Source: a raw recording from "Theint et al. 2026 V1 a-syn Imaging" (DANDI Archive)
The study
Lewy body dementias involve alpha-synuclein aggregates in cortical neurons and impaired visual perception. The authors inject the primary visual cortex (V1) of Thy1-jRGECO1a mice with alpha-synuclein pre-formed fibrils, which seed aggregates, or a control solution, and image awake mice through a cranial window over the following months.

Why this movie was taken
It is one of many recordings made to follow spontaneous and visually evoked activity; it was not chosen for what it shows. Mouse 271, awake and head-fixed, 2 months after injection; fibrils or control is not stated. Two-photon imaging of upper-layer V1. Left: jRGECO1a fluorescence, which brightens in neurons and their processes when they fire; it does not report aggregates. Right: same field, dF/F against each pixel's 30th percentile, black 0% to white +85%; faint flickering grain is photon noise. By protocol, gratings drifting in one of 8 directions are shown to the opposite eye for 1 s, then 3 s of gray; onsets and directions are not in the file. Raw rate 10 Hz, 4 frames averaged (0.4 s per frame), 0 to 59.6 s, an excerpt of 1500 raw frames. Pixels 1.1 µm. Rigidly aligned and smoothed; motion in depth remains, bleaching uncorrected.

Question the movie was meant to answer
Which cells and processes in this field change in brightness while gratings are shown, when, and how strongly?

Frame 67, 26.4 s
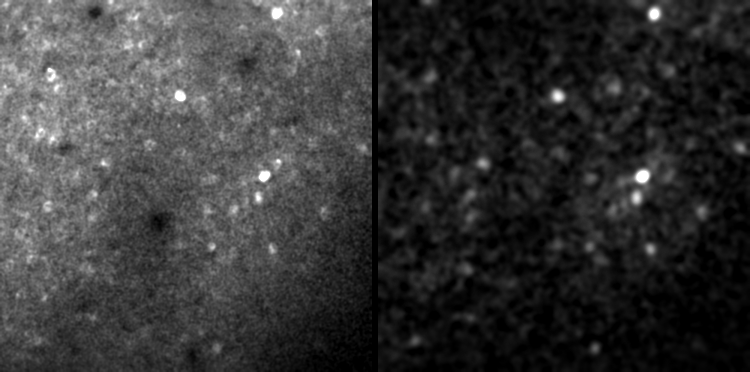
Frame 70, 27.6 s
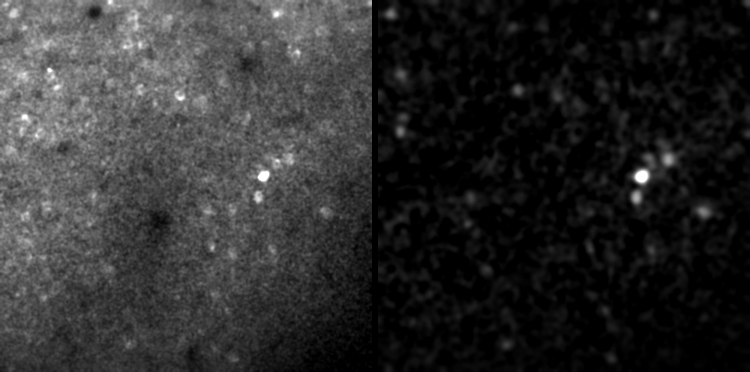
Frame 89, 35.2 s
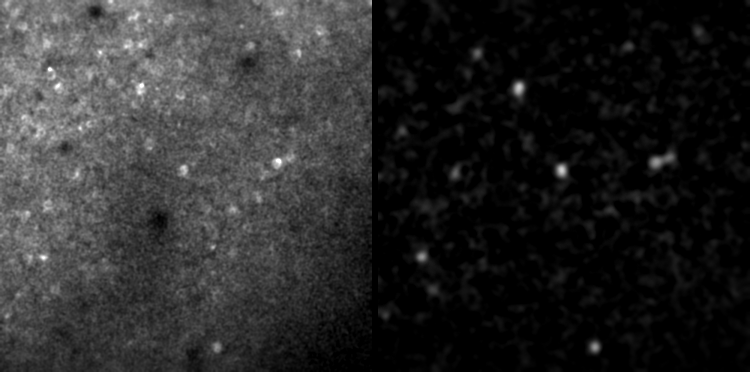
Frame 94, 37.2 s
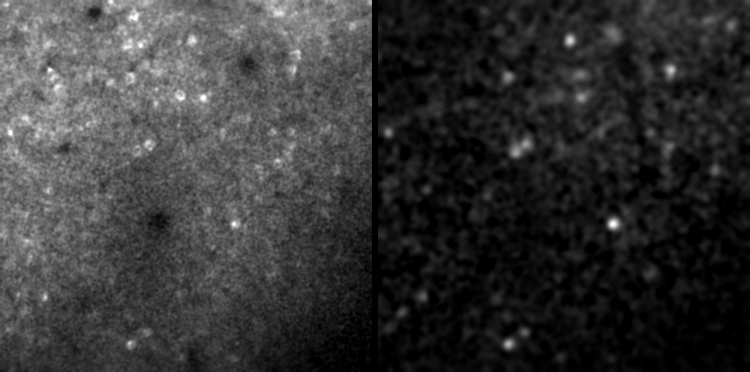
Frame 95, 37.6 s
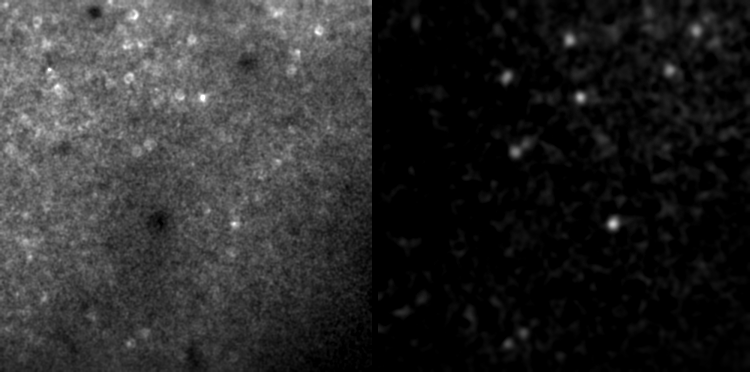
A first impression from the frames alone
The pause cell's largest bouts may themselves be tuned to the stimulus sequence. Seen: this soma's two most intense displayed bouts start at 26.4 s and 58.4-58.8 s, both about 1.2 s after grating onsets that are 32 s apart (25.2 and 57.2 s). Its bouts at 24.0 and 56.0 s, strong then weak, are also 32 s apart. The lower-edge soma likewise fires at 14.4 and 46.4 s. The notes treat pause firing as a general release from suppression, but that alone would not predict bouts that depend on which grating came before. Inference: an offset response specific to direction. Because the order seems fixed, the same timing could also be anticipation of the next grating. Against it, the strong 6.8 s bout has no counterpart at 38.8 s, where an optical dip intervenes.

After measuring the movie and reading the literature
One cell's post-grating bursts: tuning not established
A visual cortex cell that fires after each striped pattern disappears fired hardest after the same pattern in both passes of a fixed eight-pattern cycle, but in the first pass it fired after all eight, so one minute of data cannot show that it prefers a pattern.

The decisive test cannot be run: this clip holds under two rounds of eight gratings, and the claim needs several. What follows is one cell, with 17 pause ROIs of the same movie as its class.

The soma is dim while gratings should be on and rises about 1.2 s after inferred onset, soon after a 1 s grating would end. The 4 s rhythm is clear in 58 of 146 ROIs and absent in the spontaneous movie.

The reader's times are right: the two strongest sustained bouts, 26.4 and 58.4 s, lie one round apart, as do the 24/56 s and lower-edge 14.4/46.4 s pairs. A fixed order is also right: ON cells repeat their pattern at exactly eight cycles (lag-8 p < 0.001), as in three of four other grating movies.

Tuned offset firing does not follow. In round one the cell fires in 8 of 8 positions. Of 13 testable peaks, 8 have no partner 32 s later. Three of those, including the strongest, meet brightness dips, as the reader warned for 6.8 s; five do not, and the 19.2 s bout also fails in the frames after its dip. The paired amplitudes correlate (r = 0.72, p = 0.031), but detrending gives p = 0.06, ten cycles are nearly as similar as eight, and correction for picking the best of 17 pause ROIs gives p = 0.63. No pause ROI is individually significant, against a third of ON ROIs. Injected tuning of 1 SD would usually be missed, so a weak bias stays possible.

Pause amplitude follows other pause cells (r = 0.58) and, less robustly, ON responses (r = 0.64, or 0.38 without baseline subtraction); once these are regressed out, the 32 s similarity is zero. That favours shared gain, though ON responses carry the stimulus too, so real tuning could have been removed with them. State and inhibition are untested.

Processing: 0.4 s averaging and alignment cannot create 32 s pairs; the 60 s excerpt can, by offering only seven pairs and cutting off the last bout, and uncorrected depth motion can hide some partners.

The source paper could not be opened. Late, orientation-selective V1 activity after a grating is published (PMC4537103), so even a confirmed bias would be a new case of a known kind. The raw recording has 1500 frames, 150 s; averaging this cell's pause response by position would settle it.

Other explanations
1. Direction- or orientation-biased offset response on top of general release: about 20%. For: position 6 strongest twice, 3 and 5 also repeat; r = 0.72, p = 0.031; AR(1) drift alone gives r that high in only 3-6% of runs. Against: seven pairs, depends largely on one, selection-corrected p = 0.63, 8 of 13 unmatched. Power is limited: injected class tuning of 1 SD was found in 37% of runs, 1.5 SD 65%, 2 SD 92%, with 12% false hits at zero.
2. Anticipation of the next grating: under 5%. The order is fixed, but the main bouts rise just after offset; peaks late in the pause (2.8-3.6 s after onset) repeat in only some cases (20.8/52.8 and 24.0/56.0 s yes; 8.8, 12.0, 16.8, 24.8 s no). Position alone cannot separate it from rival 1.
3. Focus or brightness artefact: under 5% for the bouts themselves (confined to the soma, 0.6-0.95), but 10% or so for part of the missing second-round bouts, since 3 of 8 partners meet dips.
4. Chance coincidence in a cell picked by eye: compatible with the best explanation and with max-stat p = 0.63.

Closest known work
Nearest opened: PMC4537103 (Funayama 2015, relevant passages): awake mouse V1 neurons show a late reactivation lasting about 2 s after a 0.05 s grating flash; it is orientation selective and matches the early tuning. Same: V1 firing after the grating that depends on the grating. Differs: brief static flashes, patch-clamp and many trials; here 1 s drifting gratings, fixed order, under two rounds, and a cell quiet during the grating. What would be left as new is only tuned rebound in a grating-suppressed cell, and that is not shown here. PMC9981605 (abstract in search only): random or predictable grating sequences in V1; bears on anticipation. PMC8643497 (passages opened): alpha-synuclein cortex imaging; my word search returned no grating or offset result.

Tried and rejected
My first draft said most unmatched bouts lie outside dips; checked, this holds for 5 of 8 but not for the three strongest, so it is narrowed. Whole-population lag test (32 s rank second of lags). All-pause-class test, 27 ROIs, lag-8 0.033, p = 0.13; 17-ROI class with this soma p = 0.054, without it 0.083, p = 0.095. In one other grating movie (mouse 899) even ON cells fail the lag-8 test (p = 0.14), so its pause null is uninformative. AR(1) envelope as sole cause: unlikely (3-6%). Loss of focus for the 33-45 s quiet spell: no drop in plane similarity. Same soma at 3 months: not found. Literature searches on tuned grating-offset responses: only PMC4537103 close.

